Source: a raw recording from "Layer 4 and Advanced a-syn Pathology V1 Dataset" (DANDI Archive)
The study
Mice were injected in primary visual cortex (V1) with alpha-synuclein preformed fibrils, which seed Lewy-like aggregates, and neuronal calcium was imaged there in vivo: layer 4 at 3-6 months after injection, and other mice at a later stage.

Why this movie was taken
It is one of many recordings in the collection, made to follow layer 4 activity; it was not picked for what it shows and may be uneventful. It is a spontaneous activity run in live Scnn1a-Cre:GCaMP8s mouse 1271, 5 months after injection; the file does not say whether this mouse got fibrils or was a control. Two-photon imaging of GCaMP8s, a calcium indicator targeted mainly to layer 4 excitatory neurons; it brightens when they fire and does not label aggregates. Left: fluorescence, fixed contrast. Right: same field, dF/F against each pixel's 30th percentile in this clip, 0% (black) to +104% (white); fine speckle is noise, embossed edges are tissue motion. The clip is 59.6 s of a longer run, 150 frames, each averaging 4 raw frames taken at 10 per second, so fast events are blurred. Frames were rigidly aligned (shifts up to 5 px) and smoothed; bleaching is uncorrected. Scale not recorded; the picture may be rotated or mirrored.

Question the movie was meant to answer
Without a recorded visual stimulus, which cells in this field change brightness, how often, and are the changes separate or shared?

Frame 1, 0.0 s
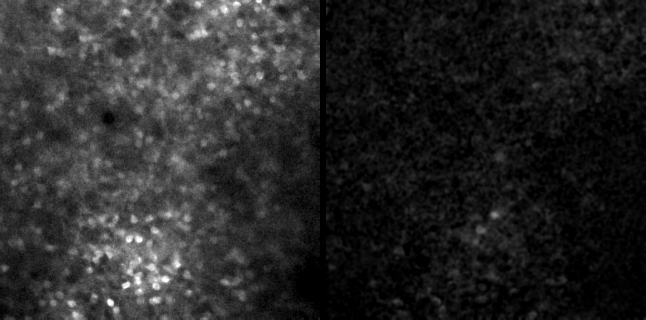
Layer 4 excitatory neurons, the main cortical recipients of visual input from the thalamus, are being filmed in V1 of a live mouse whose behavioural state was not recorded. They excite one another and pass activity on to other layers, while local inhibition limits how many fire together. Spikes open voltage-gated calcium channels, and GCaMP8s brightens as it binds the incoming calcium. Without a recorded stimulus, the run tests how thalamic drive, recurrent input and behavioural state recruit these cells, singly or together. Fibril-seeded aggregates could alter that recruitment, but this mouse's treatment is unknown and aggregates are unlabelled.

At the start the network is mostly quiet. Two neighbouring cell bodies at the edge of the densest labelled cluster stand clearly above their own baseline, with a fainter cell beside them and a weak, diffuse spot farther off; the rest stay near baseline. The pair may share input or simply overlap by chance, and one frame cannot say whether their calcium is rising or decaying. The two brightly labelled patches hardly stand out in dF/F, so their brightness mainly reflects indicator level, resting calcium or optical access rather than a current burst. The round dark gaps are probably blood vessels, which carry no indicator.

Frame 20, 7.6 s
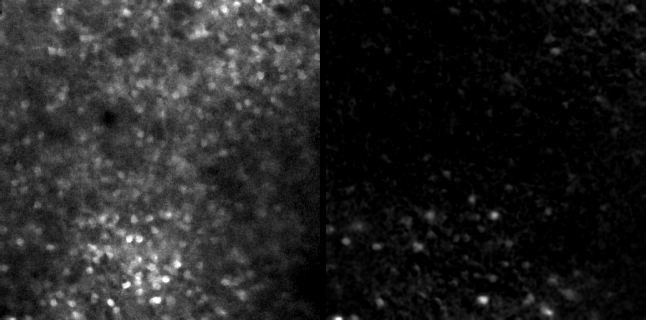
Layer 4 has moved from near quiet to a sparse, staggered bout of firing, mostly in and around the densest labelled cluster. By 3.2 s one neuron near the cluster's far edge, possibly two touching cells, has roughly doubled its fluorescence. It stays high past 6 s and is dimmer now. GCaMP8s normally decays in well under a few seconds, so this signal probably reflects repeated firing rather than one burst.

Others overlap without matching it: one neuron beside the cluster peaks near 5 s and then fades, while additional cells are bright only now. The opening pair first behaves alike, since both members fade and rise again near 3.2 s. From about 5 s one strengthens further while its partner falls back to baseline, so any drive they share is not constant. Loosely shared input or a change in arousal could raise firing odds across this region, with each cell's own inputs setting its timing; neither was measured. The streaky texture at about 2.4 s is tissue motion, not recruitment.

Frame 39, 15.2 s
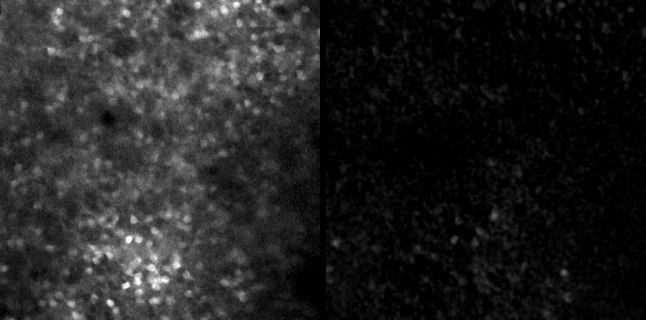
The sparse bout winds down into near quiet by 11 s, and individual neurons then fire again at separate times. Between about 9 and 10 s activity is not confined to the dense cluster: some five neurons in the second brightly labelled patch brighten together for about a second, while several cells in and around the cluster fire too, on top of a weak, diffuse rise across much of the field. This rise may include summed calcium in axons and dendrites around the firing cells, but out-of-focus light or a small focal shift could also produce it. By 11 s both have largely subsided.

Timing stays cell-specific. One neuron in the cluster peaks at 8.4 s, returns to baseline by about 11 s, flares again at 13.2-13.6 s and has nearly faded by 15 s, which fits two separate bursts each followed by calcium clearance. Its brightly labelled neighbour does not follow. Another neuron stays elevated from about 9 to 13 s, suggesting repeated firing, while a third is active from about 12 to 14 s. The second flare begins during a brief diffuse rise at 13.2 s but outlasts it, and few cells join, so it does not need a population-wide surge; each cell's own inputs probably suffice.

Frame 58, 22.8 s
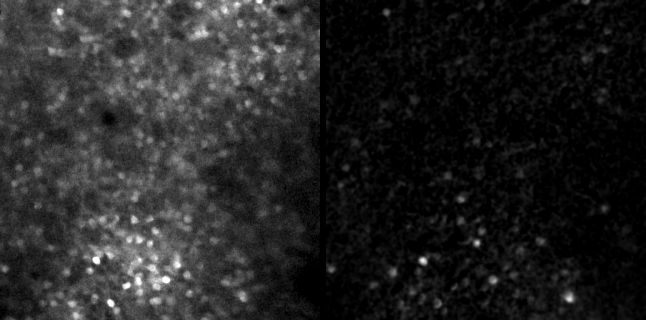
Layer 4 moves from near quiet into a second sparse bout, which builds cell by cell rather than igniting at once. At 16.4 s a weak, diffuse rise spreads over much of the field with about ten mostly weak active somata, including two distant neurons that flash for about a second, and it is gone by 17.6 s. Stronger firing follows afterwards, so this rise, whether summed neurite calcium or a small focal shift, does not mark the bout's peak.

One neuron near the dense cluster stays elevated from about 16 to 22 s and then fades, while its immediate neighbour, active from 18.4 s, strengthens only from about 21.6 s and outlasts it. Such adjacent cells could share input yet differ in threshold, inhibition or recurrent drive. A cell at the cluster's edge brightens from 18.8 s, jumps at 19.6 s and remains high, probably through repeated firing. A distant neuron peaks at 20.4 s and has about halved by 21.6 s. Another cluster cell joins at 20.8 s, and one in the smaller neighbouring group is strongest now. Raised excitability therefore overlaps across cells, but each burst keeps its own timing.

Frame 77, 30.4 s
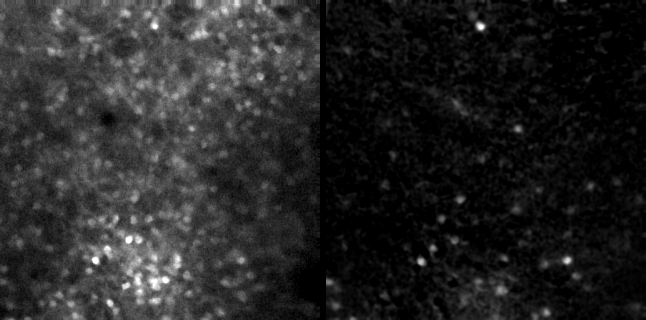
Layer 4 passes activity from one small set of neurons to another and then, from about 27.6 s, recruits more of them, so that roughly twice as many somata are elevated by 28-30 s as at 25 s. The cell at the dense cluster's edge, active since about 19 s, is still elevated and waxes and wanes with a maximum near 25 s. Lasting more than 10 s, this far outlives a single GCaMP8s transient, so it probably reflects repeated bursts, although slow calcium handling could contribute.

Another cluster neuron does the opposite: it is near baseline at 25.2 s, flares at 25.6 s, stays near maximum to about 26.8 s, dims by 28 s and is almost gone by 29.2 s. A decline lasting over 2 s fits a burst whose firing tapers, followed by calcium clearance. In the smaller group, the neuron strongest at 22.8 s fades while another rises from about 28 s. By 28.8 s a neuron in the opposite part of the field fires strongly, so prominent activity is not confined to the dense cluster. The weak diffuse rise at 26.4 s again recruits few somata, and the streaking at 28 s is tissue motion, but the added cells outlast it.

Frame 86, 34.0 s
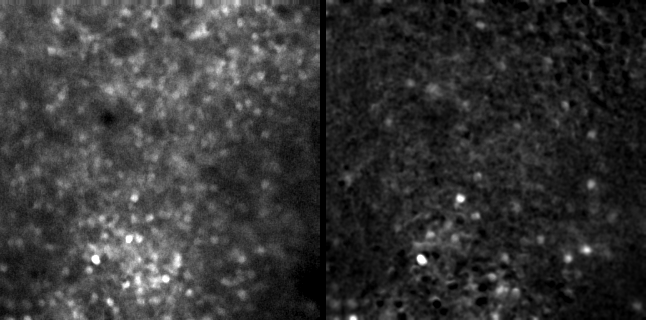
Layer 4 keeps firing in short, staggered bursts, with cells dropping out as others join. The distant neuron prominent at 30.4 s is dim by 31.2 s, while one in the dense cluster is strongest around 31-31.6 s and then weakens. At 32.0 s a handful of separate neurons start together. They include a mid-field neuron active only around 32-32.8 s and a cell between the cluster and the smaller group that fades more slowly. They stay bright at 32.4 s after the background has gone, so a brief shared input is possible. A neuron just outside the cluster is moderately bright at 30.4 s, near baseline from 31.2 to 32.8 s, then flares strongly by 34 s, which fits two bursts separated by calcium clearance. In the smaller group, one cell brightens at 33.2 s, and its neighbour, which had faded by 32.8 s, fires again at 33.6 s.

The diffuse rise is absent at 31.6 s, present at 32.0 s and gone again by 32.4 s, with embossed texture, so brain motion or a focal shift now seems likelier than the neurite calcium proposed earlier. The same texture at 34 s may exaggerate the brightest cluster-edge cell, although that cell was already active.

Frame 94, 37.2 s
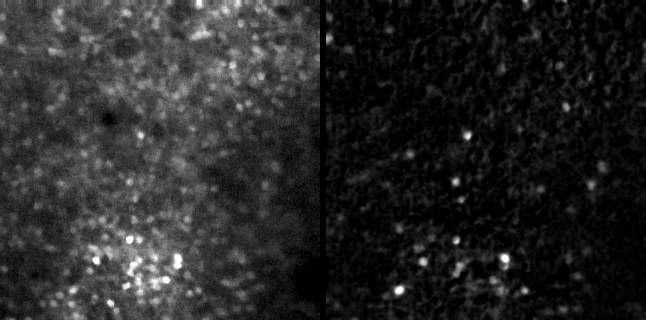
Layer 4 reaches its widest shared activity of the run so far by recruiting a fresh set of neurons as the previous ones fall silent. Onsets remain staggered, yet at 36.4-36.8 s nearly twice as many somata are elevated as at 35 s, more than independently timed bursts would usually stack up, and about a third drop out by 37.2 s. The brightest cluster-edge cell stays high through 35.2 s and then dims to about half by 36.8 s. That stepwise decline suggests real firing followed by calcium clearance, and makes motion an unlikely main cause. The neuron just outside the cluster holds until 35.6 s before fading, and the active pair in the smaller group also drops out.

Meanwhile, several cluster cells brighten by 35.2 s. Two fade by 36.8 s, but one at each side of the cluster strengthens at 35.6 s and remains high, probably through repeated spikes. Mid-field neurons join later, one at 36.0 s and two more at 36.4 s. Recurrent excitation could pass activity outward, but separate inputs under shared arousal fit equally well. Embossing inflates the weakest signals, but the stronger somata outlast the diffuse background, which falls by 37.2 s, so it does not explain them.

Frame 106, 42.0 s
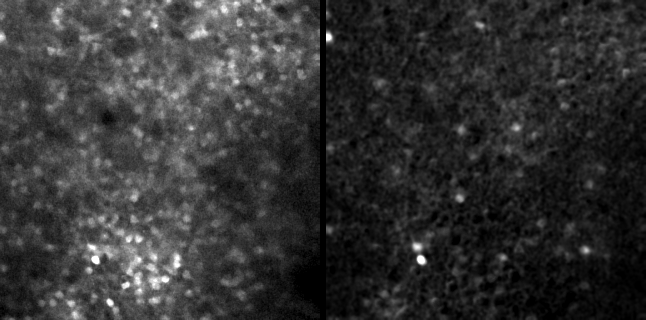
Layer 4 fires a second wave of shared activity at 38.0-38.4 s, slightly smaller than the one just before, and then falls back to a sparse state, with cells leaving at different rates. Many cluster neurons are bright alongside the mid-field cells, and most of the participants were also active at 36.4-36.8 s, so the same set is probably driven twice. Several remain bright at 38.8 s, after the diffuse background has gone, so motion alone does not explain this peak. The mid-field pair and a neuron at the cluster's margin then fade over about 2-3 s, while the cell at the cluster's opposite edge lasts until about 41 s. Such gradual declines fit tapering spiking plus calcium clearance, probably as shared drive or recurrent support weakens.

The long-active cluster-edge neuron does not follow: after its dip at 36.8 s it strengthens again by 37.6 s and stays high through 42.0 s, probably through repeated firing sustained by its own inputs. A distant cell at the field's margin also strengthens as the others fade. At 42.0 s the persistent neuron's neighbour and a few mid-field cells brighten, but the diffuse rise and embossing return too, so a focal shift may contribute and a new bout is not yet established.

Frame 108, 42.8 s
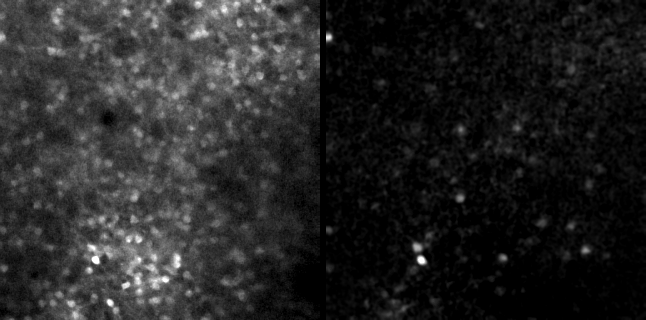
Layer 4 stays in a sparse state: a few neurons keep firing, and no new bout develops. The diffuse rise and embossing at 42.0 s are largely gone by 42.8 s, too broad and brief to need population firing, which again favours motion or a focal shift. The persistent cluster-edge neuron and its neighbour stay bright without that background, so the neighbour's rise was probably real firing. The distant cell at the field's margin also remains active.

Of the mid-field cells, one dims clearly by 42.8 s, from calcium clearance, the loss of added background, or both, while another holds nearly steady. The neuron at the cluster's opposite edge, one of the brightest cells of the 38 s wave, is still modestly elevated, so it is a leftover of earlier recruitment firing on at a lower rate rather than a new participant. Two cells beyond it are faintly visible at 42.8 s; these weak signals could be a few spikes each, but are too small and recent to show coordinated recruitment. The neighbouring pair may share input, yet their earlier onsets differed.

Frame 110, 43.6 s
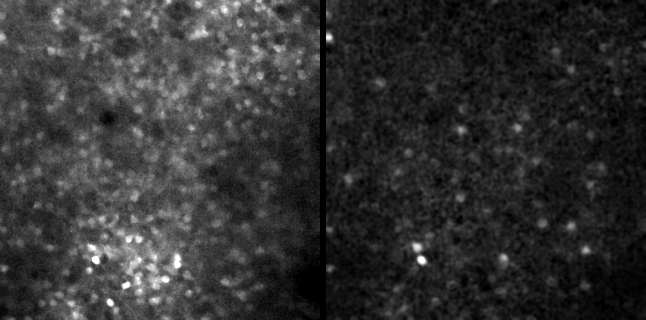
Layer 4 remains sparsely active: a few neurons sustain their calcium while others show only weak, scattered rises. The persistent cluster-edge neuron and its neighbour stay bright through 43.6 s, as do the distant cell at the field's margin and the neuron near the cluster's opposite edge, probably because spiking keeps replacing the calcium they clear. Most other neurons in the dense cluster stay near baseline, so the active pair is not recruiting its neighbourhood.

One mid-field neuron dims stepwise from 42.8 to 43.6 s even though the diffuse background rises. Added background cannot produce that fall, so calcium clearance after reduced firing is the likeliest reading. Two other mid-field cells become slightly clearer, and several faint somata emerge across the field by 43.6 s. These could be firing a few spikes under a small shared increase in drive, but the accompanying background rise could also reflect a focal shift. Wider recruitment is therefore not established.

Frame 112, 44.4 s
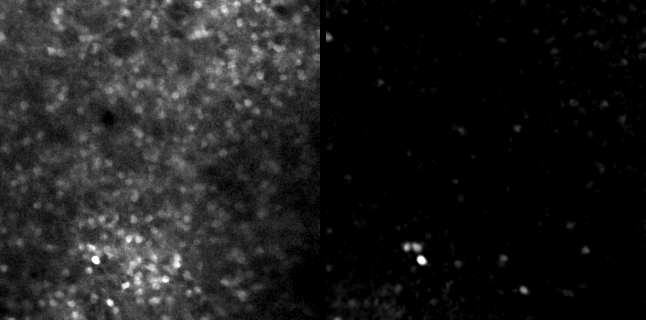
Layer 4 activity contracts to a local group at the dense cluster's edge, where a third neuron joins the persistent cell and its neighbour. This newcomer is near baseline at 43.6 s and bright by 44.0 s, a sharp onset that fits a burst of spikes loading GCaMP8s with calcium. It stays bright at 44.4 s although the background has collapsed, so added background cannot explain it. This weakens my earlier statement that the pair was not recruiting its neighbourhood: recurrent excitation is possible, but shared input or chance fits equally well.

Two other cluster neurons emerge, one weakly by 44.0 s and one more clearly at 44.4 s. Meanwhile the mid-field cells, the neuron near the cluster's opposite edge and the distant margin cell dim. Because the diffuse signal falls to or below baseline across most of the field, a focal shift probably contributes, so these declines cannot all be read as reduced firing. Wider recruitment has not developed.

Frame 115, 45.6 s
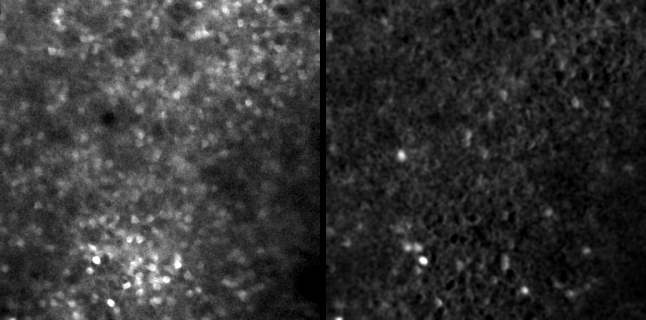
Layer 4 keeps its activity local at the dense cluster's edge, and one neuron well outside the cluster then fires on its own. The strongest of the three cluster-edge cells stays bright through 45.6 s, probably because repeated spiking keeps replacing the calcium it clears. The other two dim gradually from 44.4 s even as the diffuse background rises, so their firing has probably tapered. Their divergence means that any shared drive is not keeping all three equally active.

The isolated neuron is at baseline at 45.2 s and bright by 45.6 s. This compact jump is far larger than the surrounding background change, as expected for a spike burst loading GCaMP8s with calcium, while its neighbours do not follow. The neuron near the cluster's opposite edge persists throughout. Faint mid-field somata also emerge by 45.6 s, but the returning diffuse rise and embossing suggest motion or a focal shift, so broader recruitment remains unproven.

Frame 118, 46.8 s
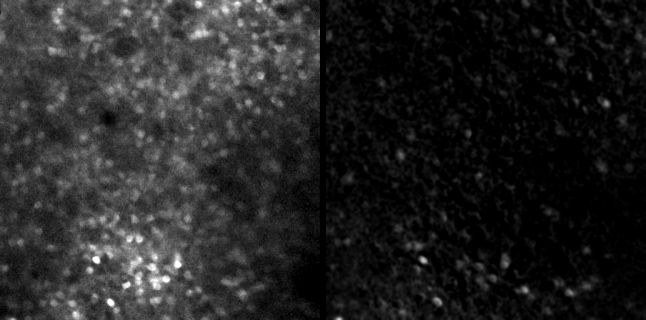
Layer 4 lets its strongest sources of activity run down while a few other neurons fire weakly, so the sparse state persists without becoming a shared bout. The isolated neuron outside the cluster fades stepwise from 45.6 to 46.8 s. Its sharp onset and slower decay over about a second fit one brief burst followed by calcium clearance, unlike the long-lasting cluster-edge cell. That cell also dims from about 46.0 s but remains visible, and its two companions have fallen to weak signals, so firing in this trio has probably tapered.

The diffuse signal falls steadily from its rise at 45.6 s, to within a few percent of baseline by 46.8 s, when streaking also appears, so motion or a focal shift probably exaggerates these declines. It cannot easily explain neurons that hold or brighten as the background falls: one near the cluster's lower-density margin strengthens by 46.4 s, and a distant cell emerges from 46.0 s. A few cluster somata appear faintly too, perhaps from a few spikes each, but wider recruitment remains unproven.

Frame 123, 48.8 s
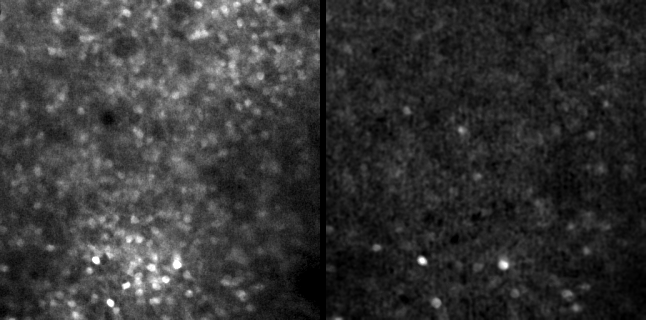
Layer 4 concentrates its strongest firing in two neurons on opposite sides of the dense cluster, while most cells around them stay near baseline. One, already moderately active at 46.8 s, brightens sharply by 47.6 s and stays high through 48.4 s before easing slightly. The other builds more gradually: at first two touching signals, probably neighbouring somata, are comparably weak, then one strengthens until it dominates at 48.8 s. The first cell stays high as the diffuse background falls at 48.4 s, so renewed spiking is likelier than a focal shift. Their different time courses suggest separate inputs more than one shared burst.

Two mid-field neurons also fire weakly and out of step: one peaks near 48.0 s and fades, while the other appears then and persists. The faint cluster somata seen at 46.8 s mostly disappear by 47.6 s, so they did not herald wider recruitment. The background rise at 48.8 s again brings few new cells.

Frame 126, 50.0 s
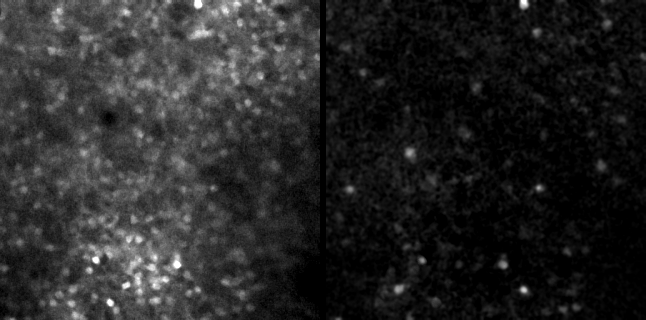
Layer 4 shifts from two dominant neurons to a scattered set that starts firing almost together, a small shared recruitment on top of the sparse state. At 49.2 s about ten somata brighten within one 0.4 s frame, in the mid-field, around the dense cluster and beyond it, and a neuron at the margin of the second brightly labelled patch follows by 49.6 s. Most stay visible at 50.0 s after the diffuse background has collapsed, so added background cannot explain them, and real spiking is likely.

Onsets are tight, but time courses still differ. A neuron at the field's lateral edge is brightest at 49.2 s and then dims, a mid-field neuron peaks near 49.6 s, and the one at the margin of the second patch is still strong at 50.0 s. A brief common input, from thalamus or an arousal change, could reach such separated cells, with each cell's own drive setting burst length. Independent timing would rarely start so many at once, so chance alone is unlikely, although a strong diffuse rise accompanies the onset.

Meanwhile the two formerly dominant cluster neurons fade. The one at the cluster's edge dims at 49.2 s while the background is still rising, so its firing has probably tapered; the other follows from 49.6 s, when background loss exaggerates the fall.

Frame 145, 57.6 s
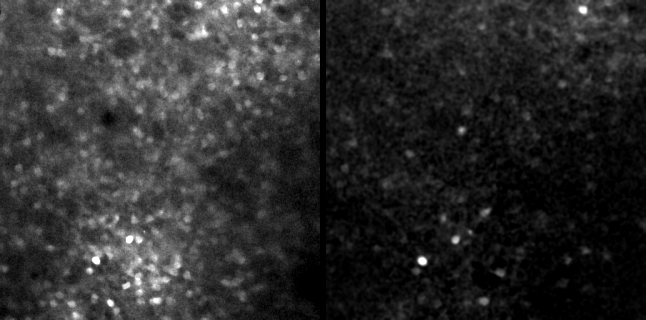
Layer 4 drops the scattered, brief recruitment of 50 s and concentrates its firing in two neurons of the dense cluster. Most cells active at 50.0 s are dim or gone by 52.4 s, so that shared recruitment did not grow into a bout. Over the same 1-2 s, one cluster neuron rises from a weak signal and another nearby also becomes very bright. Streaking and a low background mark motion then, but both stay bright at 53.6 and 55.2 s, as the background recovers, so sustained spiking is likely.

Near-matching onsets could reflect shared input or mutual excitation, yet their endings differ: one dims by 56.4 s and further by 57.6 s, while its partner stays high. A mid-field neuron visible from about 50.8 s peaks near 53 s and stays elevated for over 6 s, weakening only around 57 s, probably through repeated spikes. A neuron in the second bright patch makes a modest rise that peaks near 55 s and subsides, then flares strongly at 57.6 s, well above the local background rise, suggesting two separate bursts.

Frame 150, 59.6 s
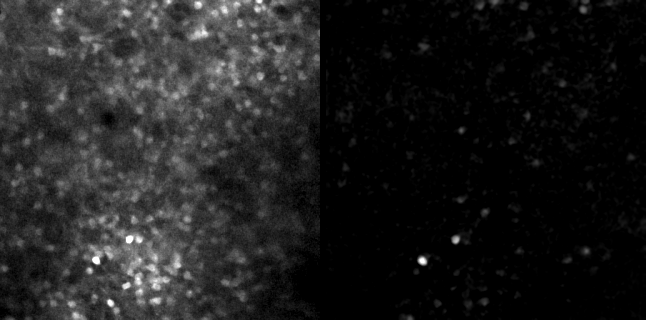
Layer 4 ends the clip with two sustained neurons in the dense cluster and a few brief, weak bursts elsewhere. The strongest cluster cell stays bright to 59.6 s, and the weaker one brightens by 58.8 s and largely holds while the diffuse background collapses to baseline, so both are probably still spiking.

The flare in the second bright patch holds at 58.0 s, dims slightly at 58.4 s although the background is still raised, and has lost more than half its height by 59.2 s, which fits a short burst followed by calcium clearance. A separate neuron in that half of the field rises from 58.0 s, peaks at 58.4 s and decays over about a second, while a mid-field cell emerges at 58.4 s and persists into the background loss before fading. Embossing at 58.4 s marks motion, and the background drop exaggerates the later declines.

Across this minute, activity is mostly cell-specific and staggered, with occasional overlap, most clearly at 36.4-38.4 s, and a near-simultaneous start of scattered cells at 49.2 s. Shared drive or recurrent input could explain that overlap, but this clip cannot separate them or reveal any fibril effect.

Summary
Layer 4 excitatory neurons receive thalamic input and excite one another, while inhibition limits how many fire together. Spikes let in calcium, which GCaMP8s reports; it fades as firing stops and calcium is cleared.

The network begins nearly quiet (0 s), then runs through sparse, staggered bouts at about 3-10 s and from 16 s onward, in which some neurons drop out as others join. The second bout widens from about 28 s, and by 30.4 s active neurons are scattered from the dense cluster to the opposite side of the field. Overlap is greatest at 36.4-36.8 s, with a second, slightly smaller wave of mostly the same cells at 38.0-38.4 s, followed by decay over 2-3 s. Firing then concentrates in a cluster-edge neuron and its neighbours (42-46 s), starts almost together in about ten scattered cells at 49.2 s, and ends with two sustained cluster neurons (52-59.6 s). Some neurons flare for a second or two; others stay bright for over 10 s, probably through repeated spiking.

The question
The movie answers this partly. Many separate neurons change brightness, inside and outside the dense cluster, while most stay near baseline at any moment. Among 159 somata picked because they changed, about 7% are clearly elevated at once on average and about a quarter at the peak. Roughly 64 have one clear episode in the minute, 62 have two to five, and the rest stay below a 25% rise or cross it too briefly to count.

Changes are mainly separate: pairs of cells are barely correlated (about 0.03), and near neighbours no more than distant cells. Sharing is nevertheless real at two moments, because the overlap at 36.4-38.4 s and the joint start at 49.2 s exceed what independent timing of the same cells gives. Two other spontaneous runs, one from this mouse, had no overlap peak clearly beyond chance, so such waves are intermittent.

These counts are approximate: 0.4 s averaging merges bursts, cells that never changed were not counted, and motion or focal shifts (46.8 s) alter weak signals. Shared input and recurrent excitation cannot be separated. Nor can a fibril effect be judged. In mice seeded through the striatum, layer 2/3 cells of somatosensory cortex were more active and more synchronous (PMC8643497), but this mouse's treatment is unknown.

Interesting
1. One cluster-edge soma is quiet for the first 18 s and then elevated almost continuously to 59.6 s, with dips near 36.8, 46.8 and 50.5 s. It could be unusually excitable or strongly driven, or handle calcium slowly. I am confident it is one recurring cell, unsure why. Targeted electrical recording with imaging, plus tracking across sessions, would separate these.

2. Neighbouring cluster-edge neurons overlap but diverge: at 42.8 s two are bright together, a third joins at 44.0 s, and by 45.6 s only one stays strong. They may share input yet differ in inhibition or intrinsic excitability. I am confident in the divergence, less in the mechanism, and nearness alone did not predict correlation across the field. Faster imaging and single-cell photostimulation could test it.

3. The diffuse signal rises and collapses within about a second. It also appears over a blood vessel, which carries no indicator, and similar swings occur in other runs, so out-of-focus light, motion or a focal shift must contribute. Most rises recruit few somata, but the two largest, at 36.0 and 49.2 s, coincide with the clearest shared recruitment, so summed neurite calcium may add to those. My confidence is moderate. A calcium-insensitive structural label, with pupil and running recordings, would distinguish them.

